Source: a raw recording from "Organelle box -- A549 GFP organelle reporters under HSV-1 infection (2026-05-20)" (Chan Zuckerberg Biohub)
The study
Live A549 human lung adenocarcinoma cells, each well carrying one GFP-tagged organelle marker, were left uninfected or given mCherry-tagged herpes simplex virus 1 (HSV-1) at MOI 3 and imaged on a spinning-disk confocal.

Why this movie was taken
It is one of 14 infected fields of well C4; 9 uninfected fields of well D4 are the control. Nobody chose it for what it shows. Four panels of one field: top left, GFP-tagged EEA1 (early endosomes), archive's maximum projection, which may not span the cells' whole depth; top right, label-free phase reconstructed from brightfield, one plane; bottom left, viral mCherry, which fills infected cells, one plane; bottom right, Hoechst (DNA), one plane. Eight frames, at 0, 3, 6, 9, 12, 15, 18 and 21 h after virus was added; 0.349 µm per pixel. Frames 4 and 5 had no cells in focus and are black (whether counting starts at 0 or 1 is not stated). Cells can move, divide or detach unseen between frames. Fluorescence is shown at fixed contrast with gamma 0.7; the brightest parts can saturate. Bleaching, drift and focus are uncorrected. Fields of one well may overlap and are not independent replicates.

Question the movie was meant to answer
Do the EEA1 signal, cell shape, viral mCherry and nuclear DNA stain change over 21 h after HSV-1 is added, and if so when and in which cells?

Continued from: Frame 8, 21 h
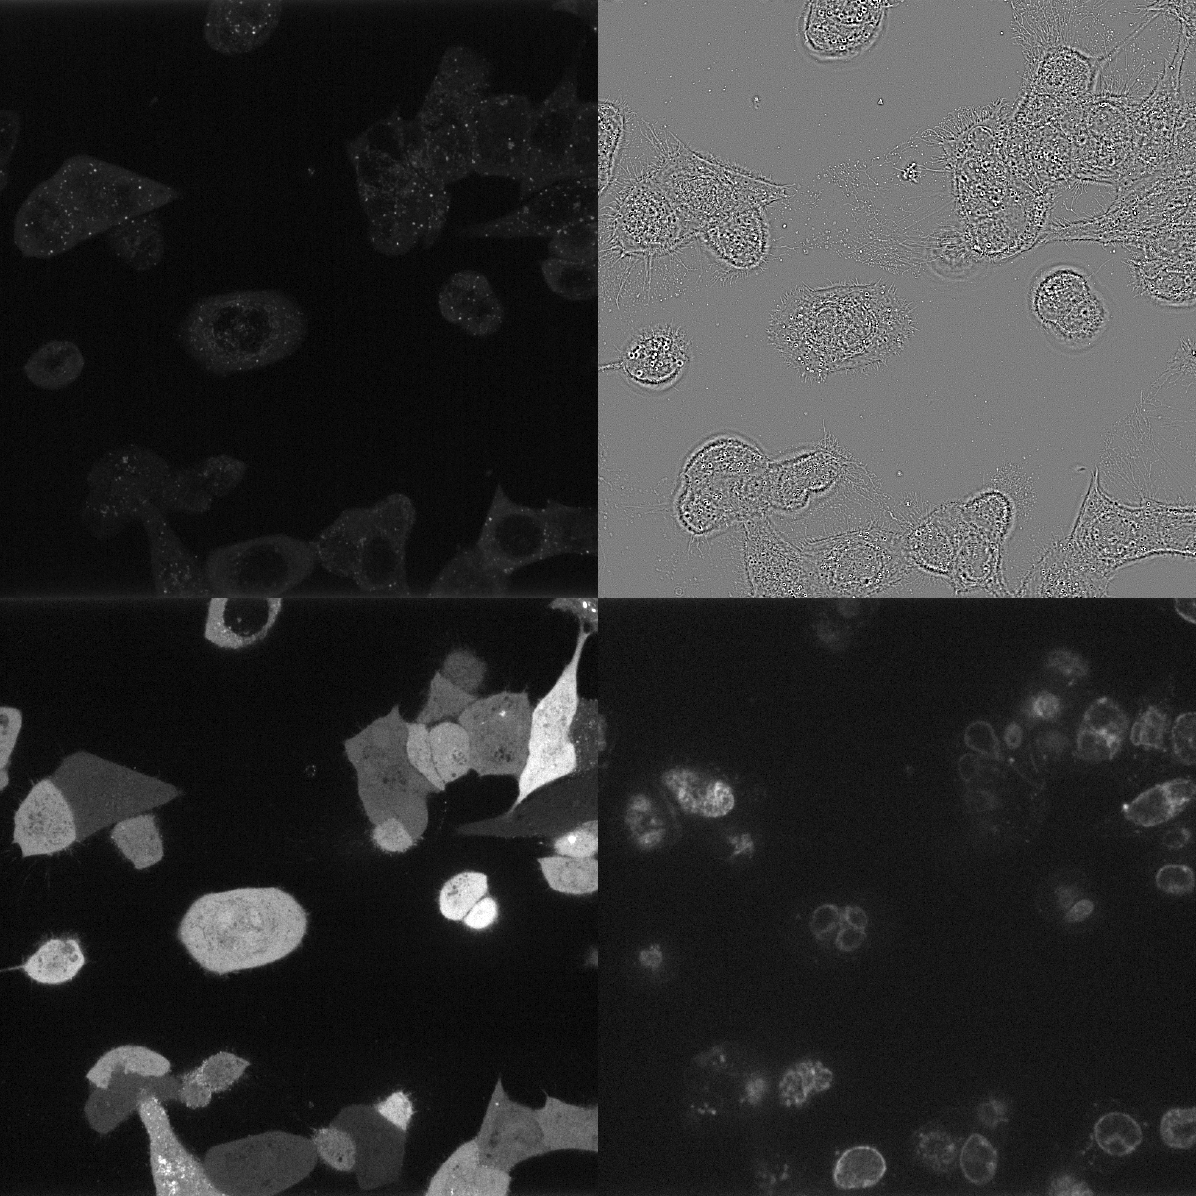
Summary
HSV-1 takes over the nucleus of these A549 cells to make viral protein and probably DNA, while actomyosin tension pulls on their adhesions and their early endosomes lose EEA1. At 0 h the cells formed mostly flat sheets with abundant EEA1-positive endosomes and no viral mCherry, although some were already rounded or had odd nuclei. By 3 h the sheets had pulled apart, leaving probable retraction fibres; poor focus hid expression, endosomes and DNA. By 6 h a subset expressed viral mCherry, DNA stain had dimmed and EEA1 puncta had begun to thin. By 15 h nearly every cell was mCherry-positive, at very different levels, and many nuclei had become thin Hoechst shells around dim interiors, probably because replication compartments pushed chromatin outward. From 15 to 21 h, margins retracted further, the lower-right sheet most. Viral protein rose in some cells, including a weak upper-sheet cell that was already brighter by 18 h. A few nuclei became beaded or clumped, and one cell rounded up and was lost from the imaging plane or died. Most cells stayed attached, with sparser, dimmer EEA1 puncta.

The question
Yes, for all four, with limits. Viral mCherry answers most clearly: absent at 0 h, patchy at 6 h, nearly universal at 15–21 h. Nuclear DNA changes from mostly textured ovals at 0 h to dim-centred outlines in a few cells at 6 h and many at 15 h, with one patchy rim by 15 h and coarse patches or clumps in a few by 18–21 h. Shape changes by 3 h and again by 15, 18 and 21 h, most in sheet margins and least in the isolated cell. EEA1 puncta fall from about 63 per 1,000 µm² of cell to 50, 35, 24 and 20 at 6, 15, 18 and 21 h. Three uninfected fields instead spread, keep textured nuclei and mitoses, and hold 63–83 puncta per 1,000 µm², so bleaching and culture time do not explain the changes. Two other infected fields change the same way; in one that stayed in focus, most mCherry onset and many nuclear shells came between 6 and 12 h, the time unseen here. Each condition is one well, fields may overlap, and a mock inoculum is not documented, so the early retraction is the least securely viral change.

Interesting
1. Chromatin remodelling does not track reporter level. A weakly mCherry-positive cell in the lower sheet has a sharp Hoechst rim at 15–21 h. Even modest viral expression may suffice to reorganize the nucleus, or mCherry may report poorly on replication. I am fairly sure of the mismatch, not its cause. Staining ICP8 and labelling new viral DNA with EdC, cell by cell, would test it.

2. The isolated multilobed cell keeps its footprint but loses most EEA1 puncta: about 86, 55, 41, 23 and 19 at 0, 6, 15, 18 and 21 h. They were densest near the nuclei at 0 h; by 15 h the brightest lay toward the periphery, with a faint network around the nuclei, and by 21 h few bright ones remained. Elsewhere, HSV-1 first gathers early endosomes beside the nucleus and later spreads them again [PMC7948757]. Here, loss of EEA1 from endosomes fits better than inward movement alone. My confidence is moderate, from one cell. Frequent z-stacks with Rab5 and a PI3P probe would separate endosome loss from EEA1 release.

3. The stalk-like lower-left cell has a few weak mCherry clusters at 15 h and many bright ones at 18–21 h, as its whole body brightens about threefold. They could be viral protein assemblies or mCherry in lysosomes. My confidence in the cause is low. LAMP1 and capsid staining could distinguish them.

